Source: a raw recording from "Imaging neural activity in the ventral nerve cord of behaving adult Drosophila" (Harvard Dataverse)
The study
The authors open the dorsal thorax of adult Drosophila to image the nerve cord and neck connective by two-photon microscopy while the tethered fly moves its legs on an air-supported ball.

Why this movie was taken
It is one whole trial of many, collected to assess the functional properties of DNa01, a pair of descending neurons (brain to nerve cord) not previously characterised. Left: x-z cross-section of the neck connective in an adult female, DNa01 > GCaMP6s, tdTomato; 0.208 µm/px horizontally, vertical is depth (scale unknown, spots elongated by the optics). Cyan: GCaMP6s (calcium); red: tdTomato (activity-independent); white: both. Cyan rising relative to red reports calcium; shared changes or shifts suggest tissue motion, which is not corrected. Spots are not individually identified and may include other axons; the fly's left/right is unrecorded. Right: simultaneous infrared side view, with computed yellow tint on pixels that moved; black where video is missing (it covers 0.8-245.4 s). 300 frames, 0.821 s apart, each a smoothed mean of two scans with one behaviour snapshot, so steps and walking direction are not resolved. Air puffs at 232.0 and 240.5 s. No control group.

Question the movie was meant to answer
Does calcium in these axons change during the trial, in which spots and when, and is there any relation to the fly's movement?

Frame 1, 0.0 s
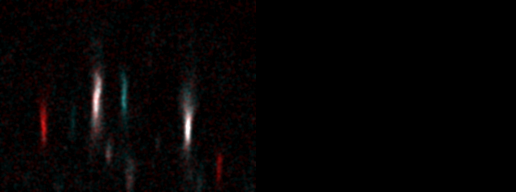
The fly's neck connective is the cable through which a limited set of descending neurons carries brain commands to the leg circuits of the ventral nerve cord. DNa01 is one such left-right pair, with one axon passing down each side, and other recordings have linked its activity to steering during walking. When an axon fires, voltage-gated channels admit calcium, GCaMP6s brightens, and the signal fades over a second or more, so what we read is smoothed spiking. tdTomato ignores calcium and controls for movement of the neck tissue. The trial asks whether calcium in these axons follows the fly's spontaneous movement and, late on, its response to air puffs.

At the start, two well-separated profiles contain both proteins strongly and are probably the DNa01 pair, though this is unconfirmed. A neighbour of one of them shows mostly GCaMP6s, while two outlying profiles show almost only tdTomato; fainter, mixed profiles lie among them. These differences could reflect unequal expression, other axons or, for the tdTomato-only profiles, autofluorescence, as easily as calcium level. One frame therefore gives a baseline, not evidence of firing or silence. The behaviour video has not begun, so whether the fly is resting or walking is unknown.

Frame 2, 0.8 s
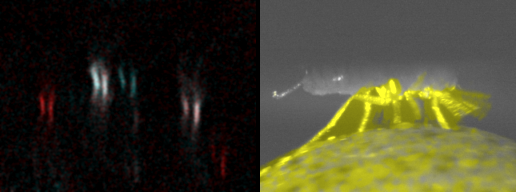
The fly is probably already active, and its movement seems to be pulling on the neck connective. Every profile is now doubled with about the same sideways spacing, including the tdTomato-only ones, and most sit at a shallower depth. Axons cannot duplicate in under a second, so the cable most likely moved between the two scans averaged here. Leg pushing, or muscle and gut movements passed through the opened thorax, could do this.

The first video view shows the legs planted on the ball, with movement marked on the legs and across the ball's surface. This suggests walking or vigorous pushing, although one snapshot cannot separate them.

Within the probable DNa01 pair, GCaMP6s looks slightly stronger relative to tdTomato on one side and weaker on the other. Opposite changes could mean unequal drive to the two axons, but displacement has split and dimmed both signals, so this is only a hint until the ratio persists in steadier tissue.

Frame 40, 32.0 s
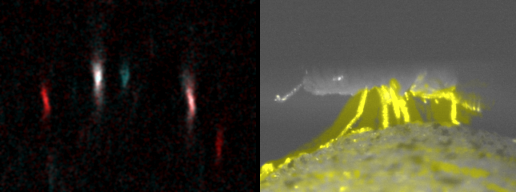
Calcium rose in both candidate DNa01 axons as the fly worked the ball, but one led, and both fell when the fly stopped. The axon nearer the GCaMP6s-rich neighbour gained GCaMP6s first, peaking at about 2.5 s while its partner still leaned toward tdTomato. This strengthens the earlier hint of unequal drive. The farther axon rose from about 2.5 s, passed its partner by 6.6 s, and both stayed GCaMP6s-rich until 28.7 s, with legs and ball moving in every frame. Sustained firing during walking is the simplest explanation. The tdTomato-only profiles kept their balance throughout, so tissue displacement explains this poorly.

From 29.5 to 31.2 s the legs and ball were still. The farther axon's GCaMP6s-to-tdTomato ratio fell by about half between 28.7 and 32.0 s, and the nearer one's by roughly a quarter, so they may have lost drive, or cleared calcium, at different rates.

Now, at 32.0 s, the legs and ball are moving again, yet the farther axon is at its lowest so far. Low calcium at a restart is expected if the slow indicator still reflects the pause.

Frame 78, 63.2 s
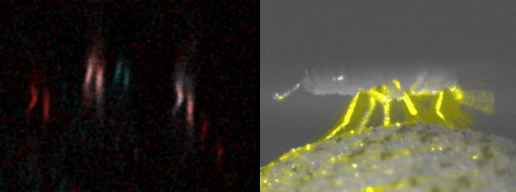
Calcium in both candidate DNa01 axons follows bouts of activity, rising over seconds when the ball turns and falling in each pause. On restarting, the nearer axon recovered within about a second, by 32.8 s, whereas the farther took several, until both were GCaMP6s-rich at 36.9 and 42.7 s. During stillness from 46.0 to 49.2 s both shifted toward tdTomato, the farther more deeply. Renewed leg and ball movement from 50.9 s then favoured the farther axon.

From 55.0 to 56.6 s legs at one end of the body lifted and swept while the ball was nearly still, probably grooming, and calcium fell in both axons. Leg movement that does not turn the ball therefore seems not to sustain them. The fall continued into stillness at 58.3 s, the strongest tdTomato dominance so far in the nearer axon. A short bout from 59.1 s raised the nearer axon most, before another pause at 61.6 to 62.4 s.

At 63.2 s the legs and ball are moving again, the profiles are doubled, and neither axon has yet gained GCaMP6s, as expected at the very start of a bout. The tdTomato-only profiles and the GCaMP6s-rich neighbour kept their balance, so displacement is a poor explanation. Drive tied to walking or arousal could command movement or report it.

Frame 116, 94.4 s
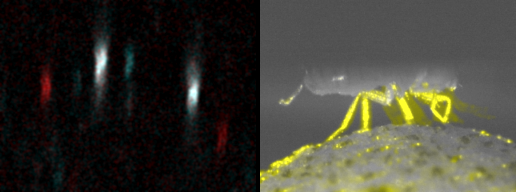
Calcium in both candidate DNa01 axons again rose with movement and sagged in pauses, and the lead passed from one axon to the other. The movement begun at 63.2 s did raise calcium, mainly in the axon farther from the GCaMP6s-rich neighbour, until 65.7 s. A pause then returned both to low levels, and 68.1 s catches the legs just starting again. Both rose together to about 71 s.

From 73.9 to 78.0 s the pair separated: the farther axon stayed high and climbed while the nearer one sank and stayed low, through a short pause and renewed ball movement. The nearer caught up only slowly, reaching a high level by 82.1 s. Both sagged at 83.7 s, an almost motionless moment. The order then reversed. From 84.5 to 87.0 s, with vigorous leg and ball movement, the nearer axon was GCaMP6s-rich while the farther fell to its lowest since 68.1 s, recovering by 89.5 s.

Alternating leads argue against one axon simply carrying more indicator. In other work the left-right difference in DNa01 calcium tracks turning (PMC12778575), so turns in opposite directions could explain the swap, but direction is not resolved here. Both axons remain GCaMP6s-rich now, with the ball moving less. The tdTomato-only profiles gained no GCaMP6s.

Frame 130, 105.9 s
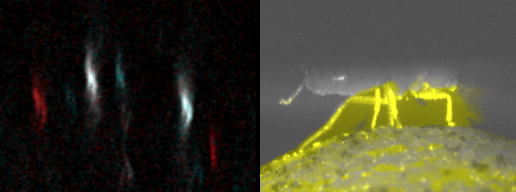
Both candidate DNa01 axons stay calcium-rich through more than ten seconds of vigorous leg and ball movement, but again not equally. The axon farther from the GCaMP6s-rich neighbour keeps a strong GCaMP6s share throughout. The nearer one slips toward tdTomato between 96.0 and 100.1 s, then regains GCaMP6s by 101.8 s and still holds much of it now. Because GCaMP6s decays within seconds, calcium this persistent probably needs continuing spikes rather than leftovers from the 89.5 s bout.

The ball is moving at every time sampled here, so the nearer axon's dip is not explained by a visible pause. Lower drive to one side, as in a turn, is one possibility, but neither direction nor step timing can be read.

The neck is being pulled hard: all profiles bend, split and shift together, and deeper mixed profiles come and go, probably as other processes move through the imaged plane. The tdTomato-only profiles keep their balance, so displacement alone accounts poorly for the one-sided dip.

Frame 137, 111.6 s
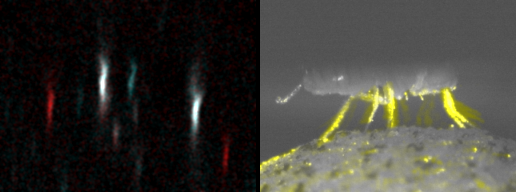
Both candidate DNa01 axons hold raised calcium through a brief pause, which fits a signal that sums spikes over seconds rather than tracking each leg movement. At 107.5 s the legs and ball are almost still, yet both axons keep a strong GCaMP6s share. Slow indicator decay could bridge so short a gap, or firing may have continued; the snapshots cannot separate these.

Vigorous movement returns from 108.3 to 110.8 s. The axon nearer the GCaMP6s-rich neighbour leans toward tdTomato at 108.3 s and recovers by 110.0 s. Its partner leans slightly that way at 110.8 s. Each shift is brief and coincides with split profiles, so I would not read them as separate changes in drive.

The neck connective itself tracks the effort more closely: the main axon profiles become compact at 107.5 s and again now, with the legs still moving but the ball quieter. This supports leg pushing, or body movements accompanying it, as the source of the displacement.

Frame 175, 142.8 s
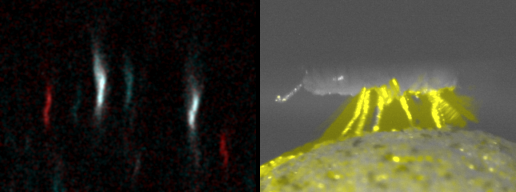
Calcium in both candidate DNa01 axons falls as the fly stops, then returns when it walks again. The fly was already still at 112.4 to 113.3 s, and the farther axon began falling there. A short bout of leg and ball movement from 114.1 to 115.7 s raised only the axon nearer the GCaMP6s-rich neighbour. At 116.5 s legs at one end of the body are lifted and moving while the others stay planted and the ball is nearly still, probably grooming. Both axons keep falling, reaching their lowest in this interval in complete stillness at 119.0 s. As at 55.0 to 56.6 s, grooming-like leg movement fails to hold calcium up.

From 119.8 s all visible legs and the ball are moving, and GCaMP6s builds in both axons together over three to four seconds. A single still moment at 129.7 s is followed by a slight dip in the nearer axon, while the farther is clearly GCaMP6s-rich at 132.1 s. Both are high by 137.9 s and remain so now. The two axons therefore respond alike to this long bout but not to the short one. The tdTomato-only profiles gain no GCaMP6s, supporting a calcium change. Whether the axons drive the walking or merely accompany it remains open.

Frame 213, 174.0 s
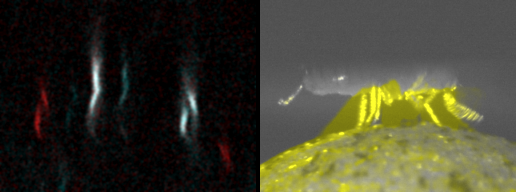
Both candidate DNa01 axons hold high calcium through about 30 seconds of almost unbroken leg and ball movement, so drive to these neurons probably continued rather than each axon coasting on slow GCaMP6s decay. The only full pause falls at the beginning, at 143.6 s. The axon nearer the GCaMP6s-rich neighbour sags there and stays lower until 146.1 s, though the legs and ball restart by 144.4 s, while its partner loses less and recovers sooner.

From 146.9 s onward each axon's GCaMP6s share varies by only about five to seven percent around a steady level. The slight tdTomato lean of the nearer axon at 147.7 and 169.1 s lies close to that scatter, so I would not read either as a change in drive.

The neck is bent and split repeatedly, yet both axons keep their GCaMP6s share and the neighbour and tdTomato-only profiles keep their balance, so displacement explains the sustained signal poorly. A plateau this flat could mean steady firing in both axons, or an indicator near the top of its working range, which would hide moderate changes such as those expected during turns.

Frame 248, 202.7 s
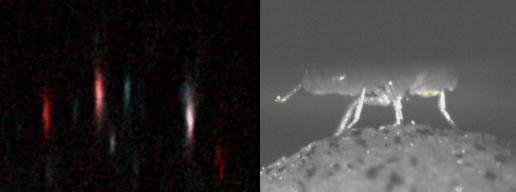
Calcium in both candidate DNa01 axons falls, rebuilds and falls again as the fly stops and restarts, and the pair then separates. During stillness at 178.1 to 178.9 s both shift toward tdTomato. Vigorous leg and ball movement from 179.7 s restores GCaMP6s, first in the axon farther from the GCaMP6s-rich neighbour at 180.6 s, with both level by 188.8 s. The fly then stops, from about 189.6 to 192.0 s, and by 192.9 s both have lost much of their signal, the nearer earlier and further.

A bout of leg and ball movement from 193.7 to 195.3 s returns the farther axon almost to its walking level but barely lifts the nearer. At 197.8 s, with a raised leg moving and the ball almost still, both are already declining; this looks like grooming and again does not sustain calcium. A second short bout near 201 s leaves the nearer axon low.

The fly is now motionless, with some GCaMP6s left in the farther axon and the nearer tdTomato-dominated. Both fell to similar low levels at 58.3 s, so a fixed difference in expression is unlikely, and unequal drive or different clearance is more plausible. The tdTomato-only profiles keep their balance.

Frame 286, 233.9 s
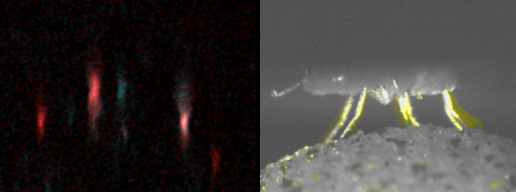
Calcium in both candidate DNa01 axons rises with one more effort, then sinks to a shared low through the longest rest of the recording so far. Leg and ball movement from 204.4 to 207.6 s lifts both. The axon nearer the GCaMP6s-rich neighbour gains more, from a lower start, while its partner remains higher. From 209.3 to 233.1 s the legs and ball are still. The signal in each axon decays smoothly, with a time constant of about three and a half seconds, and levels off from about 220 s at nearly the same ratio in both. This is the clearest resting level in the trial, and it weakens unequal expression as the reason for their divergence at 202.7 s.

Small movements of the body's underside continue during rest without raising GCaMP6s. Deeper mixed profiles also come and go, so the imaged plane drifts even without leg effort.

The air puff at 232.0 s is followed by a one-sided rise. By 233.1 s, before the legs visibly move, the farther axon's GCaMP6s has climbed by about a third with its tdTomato unchanged. It is still raised now, as the legs begin to move, and its partner is flat. The puff or the preparation to move could supply this drive, but video and imaging are aligned only to about one frame, so the order is uncertain.

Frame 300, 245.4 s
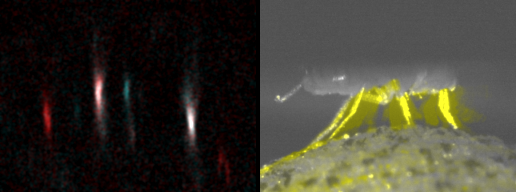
Each air puff is followed by movement and a calcium rise, led by the axon farther from the GCaMP6s-rich neighbour. After the first puff the legs and ball are moving by 234.7 s, and that axon reaches roughly its walking level at 236.4 s while its partner does not respond. At 237.2 to 238.0 s legs at one end of the body lift and sweep with the ball quiet, probably grooming, and the signal falls. At 239.6 s the fly is still and the farther axon has lost about half of its rise, so it enters the second puff above rest.

At 241.3 s, 0.8 s after the second puff, legs and ball have begun to move but calcium is little changed. From 242.1 s, as movement strengthens, both axons gain. The farther reaches about the same peak as before, by 242.9 s, and the nearer now joins, climbing to 245.4 s but staying lower. The second response is therefore broader across the pair rather than larger in the leading axon. The tdTomato-only profiles gain no GCaMP6s, though the neck is pulled at 242.9 s.

The one-sided first response suggests a directed reaction, perhaps a turn, but direction is not resolved. Two puffs cannot separate sensory drive from drive tied to walking or arousal.

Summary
Descending axons carry brain commands through the neck to leg circuits. Spiking admits calcium, which GCaMP6s reports over seconds, while tdTomato controls for tissue movement. Two profiles, probably the DNa01 pair, gained GCaMP6s whenever the fly worked the ball and lost it whenever the fly stopped. GCaMP6s was roughly twice as bright during ball movement as in stillness, while tdTomato hardly differed. Calcium stayed high through long bouts (about 7-29, 89-112, 122-142 and 147-177 s) and fell in pauses (29.5-31.2, 46.0-49.2, 57.4-58.3, 118.2-119.0, 190.4-192.0 and 209.3-233.1 s). In the longest rest both axons decayed with a time constant near 3.4 s to a similar low. Legs moving with the ball quiet did not sustain calcium. The axons usually rose together, but either could lead. Both air puffs were followed by a rise in one axon; its partner joined only after the second. Vigorous movement also bent and split the profiles, probably because leg effort pulled on the neck.

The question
Yes: calcium changes in the two main profiles, and it follows movement closely. Ball movement smoothed over 3-4 s correlates with the GCaMP6s-to-tdTomato ratio at 0.93 in the nearer axon and 0.87 in the farther. GCaMP6s in the neighbour and the tdTomato-only profiles stays almost uncorrelated (0.2 or less), so displacement cannot explain it. Apparent exceptions are mostly lag, with low calcium just after a restart and high calcium just after a stop. The other trials in this dataset, from two other flies, show the same relation more weakly (0.74-0.84). This fits reports that many descending neuron types are more active during walking (PMC12778575). Axon identity, walking direction and causation are unresolved. Two puffs cannot separate sensory drive from movement-related drive.

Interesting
First, the pair is not always equally active, and the imbalance changes sign. The axon nearer the GCaMP6s-rich neighbour was ahead at 0.8-4.9, 29.5-37.8, 85.4-87.8 and 113.3-119.0 s; the farther at 73.9-78.8, 189.6-205.2 and 233.9-244.6 s. Left-right differences in DNa01 activity accompany turning in other recordings (PMC12279373, PMC12778575), so turns are a good candidate, though different calcium clearance could contribute. I am fairly sure of the mismatch and unsure of its cause. Comparing the difference with ball rotation would test it.

Second, in grooming-like episodes, with legs lifted and the ball quiet (55.0-56.6, 116.5, 197.8 and 237.2-238.0 s), calcium kept falling, so DNa01 may be recruited by locomotion rather than by any leg movement. In population recordings most descending neurons encode walking and far fewer encode grooming (PMC9605690). I have moderate confidence, because each episode followed a bout and was short. Long isolated grooming bouts, then silencing or activating DNa01, would test this.

Third, after the first puff the farther axon rose by 233.1 s, before leg movement was visible, while its partner stayed flat. This could be sensory drive or preparation to move, but it is one event and the video is aligned only to about one frame. Many puffs from each side, with and without a movement response, would separate these.

